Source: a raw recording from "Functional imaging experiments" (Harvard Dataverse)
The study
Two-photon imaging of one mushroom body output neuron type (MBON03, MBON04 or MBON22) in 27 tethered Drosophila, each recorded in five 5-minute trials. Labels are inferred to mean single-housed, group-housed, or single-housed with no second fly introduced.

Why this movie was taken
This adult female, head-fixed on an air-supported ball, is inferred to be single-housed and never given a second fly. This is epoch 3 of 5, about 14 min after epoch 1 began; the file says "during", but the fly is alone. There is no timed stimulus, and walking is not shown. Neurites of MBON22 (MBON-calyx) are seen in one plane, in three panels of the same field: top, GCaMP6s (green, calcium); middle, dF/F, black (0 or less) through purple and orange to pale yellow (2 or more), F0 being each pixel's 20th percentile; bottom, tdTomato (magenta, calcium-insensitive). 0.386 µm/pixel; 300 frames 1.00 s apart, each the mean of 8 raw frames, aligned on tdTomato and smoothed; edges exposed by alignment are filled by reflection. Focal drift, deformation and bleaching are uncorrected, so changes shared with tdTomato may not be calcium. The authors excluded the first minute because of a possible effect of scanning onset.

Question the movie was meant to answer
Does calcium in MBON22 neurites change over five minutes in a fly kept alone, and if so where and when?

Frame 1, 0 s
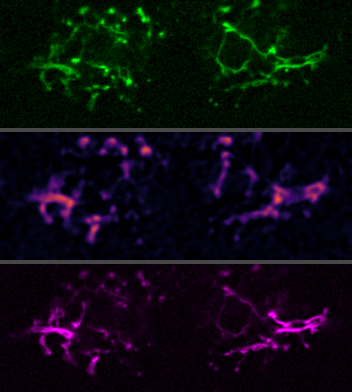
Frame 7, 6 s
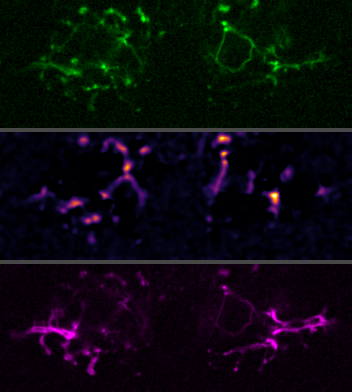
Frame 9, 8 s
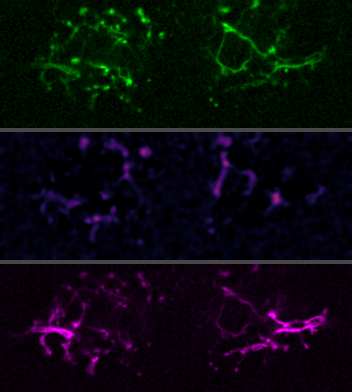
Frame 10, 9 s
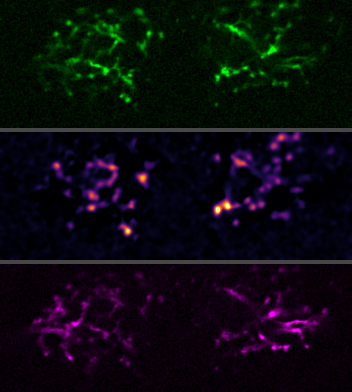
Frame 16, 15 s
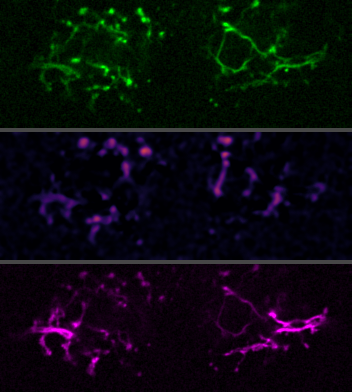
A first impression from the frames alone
A second class of neurite has bright GCaMP6s, weak tdTomato and no detectable part in the main bouts. Seen: the loop and gap-facing neurites stay bright in GCaMP6s at 119-120, 165 and 258 s, when the main branches are nearly dark, and do not join the large rises at 206-223 s. The class occurs in both arbors in roughly mirror positions. The earlier notes put its GCaMP6s relative to tdTomato at about sevenfold that of the quiet main branches and nearly constant. Inference: either another bilateral neuron type is labelled, or one MBON22 compartment holds high, steady calcium, possibly near indicator saturation. If another neuron is included, whole-field averages in this data set would dilute or distort MBON22's signal. If it is the same cell, a steady compartment beside a strongly fluctuating one would be notable.

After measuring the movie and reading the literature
Two activity patterns share one MBON22 recording
In one fly, branches recorded as a single memory-circuit neuron type fall into two interwoven sets on both sides of the brain, with different dye balance and no share in each other's simultaneous activity, so two different neurons may be being averaged together.

What could not be tested comes first: nobody has traced these neurites, the driver is unstated, indicator range was not calibrated, and only one fly could be opened. The cause is therefore inferred.

MBON22 is one cell per hemisphere, with terminals in the crepine on both sides. The two facing arbors here are probably those terminals, though the record names no region.

The observation holds in five of five epochs of this fly. The ratio of GCaMP6s to tdTomato divides the neurites into two populations, with 6-11% of pixels between. One, mostly lateral, is rich in tdTomato and shows bouts lasting tens of seconds. The other, mostly towards the gap and including the thin loop, has about a third as much red. Classes set by ratio and by time course agree in 278 of 279 region-epochs, with 13 intermediate regions left out. Within each class all regions share one component across both sides (165/165 and 114/114), although single high-class regions are weakly correlated. The high class takes no detectable simultaneous part in the bouts: all five confidence intervals include zero, and four exclude a 5% share, while the fifth allows 10%. The ratio difference is eightfold only in quiet periods, fourfold at median and 2.5-fold at peaks.

Two corrections limit the interpretation. The second class is not steady: its ratio drifts, largely with bleaching, it fluctuates on its own, and in epoch 5 it dips early at good focus. Nor is it wholly independent: in two of five epochs its slow signal falls 5-10 s before the other class rises, beyond a shift null (r -0.54 and -0.41). That could be a connection, opposite drive, or chance in short, slow records.

Two units spanning both sides could simply be the left and right MBON22 cells. They should swap places in the mirror, and the classes do not (0.63-0.72 same, 0.12-0.21 swapped), but a single tilted plane leaves this open. I favour a second labelled cell type at about 55%, homologues at 25%, compartments of one cell at 14% and optical causes at 6%. Where the classes meet, the display is clipped, so their continuity cannot be judged. Averaging and smoothing would blur two modes together rather than create them.

The nearest known work reports that off-target cells vary with reporter in split-GAL4 lines, but I found none described for MBON22 drivers. What is new is only the functional sign of two units in this one fly. If they are two cells, a whole-field average mixes them; whether the authors' masks avoid this is unknown, since their paper was not found.

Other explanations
Left and right MBON22 homologues, about 0.25. For: one cell per hemisphere, each with bilateral terminals, predicts two units each spanning both arbors. Against: symmetry demands that homologues swap places, but same-class mirror is 0.63-0.72 and swapped 0.12-0.21 in 5/5 epochs; similar tdTomato is also expected. However, one-way swapped matches reach 0.35-0.60 if axis and height shift freely, mostly at or near the search edges, and one tilted plane cannot exclude this rival.
One cell with two compartments, about 0.14. For: the classes touch at a blob; lagged inverse coupling. Against: no zero-lag share, and a 3x tdTomato difference. Steady saturated calcium does not account for all: in epoch 5, at good focus (red similarity 0.97-0.98), high-class green dips to about 0.70 of its later level early on. Epoch 4 dips to 0.47 but with poor red match (0.74), and epochs 2-3 show no clear dip. Near-saturation at other times was not calibrated.
Optical artefact, about 0.06. For: focus shifts are real (red similarity 0.89-0.93 at 165, 240, 258 s). Against: interleaved classes in one plane; low-class green changes about threefold without matching red; results unchanged by motion selection or by removing clipped pixels. The high-class dF/F spots at 165, 240, 257 s are probably focus.

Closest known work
Nearest: PMC4273437 (opened): MBON-calyx/MB-CP1, one cell per hemisphere, bilateral crepine terminals, drivers MB622B and MB242A; off-target cells vary with reporter (MB002B example). Same: anatomy and a likely cause. New here: a functional sign, in one fly labelled MBON22, of two units in one field.
PMC10945696 (opened): number of MBONs and off-target labelling differ between effectors; nothing on MBON22 in passages returned.
PMC4273436 (opened): MB242A listed as MBON-calyx only; behaviour.
PMC7909955 (opened): MBON22 among typical MBONs; no physiology.
PMC7541083 (abstract only): localised activity within the APL neuron; same kind as the compartment rival, different cell.

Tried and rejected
Could processing produce it? It is a single plane, so there is no projection. Averaging 8 raw frames hides fast events and smoothing blurs ratios towards the middle; neither would create two modes, but both, with axial overlap, can create the intermediate ROIs. Edge-reflected rows: top 6 excluded. No excerpting: all 300 frames decoded; results hold with all frames after 60 s as well as the best 70%. The dF/F panel was not used for the class tests. Clipping: about 0.1% of all display pixels, but concentrated in the brightest structures; removing them changes nothing except the blob.
Withdrawn from my first version: 'independent' without qualification (lagged coupling in 2/5); 'the high class carries 0.1% of the bout signal' (it is a log slope); the boundary at the blob as evidence of separate cells (clipped, and dim pixels are crossed on the path); injection as a positive control (algebraic). The scan-onset dip is clean only in epoch 5.

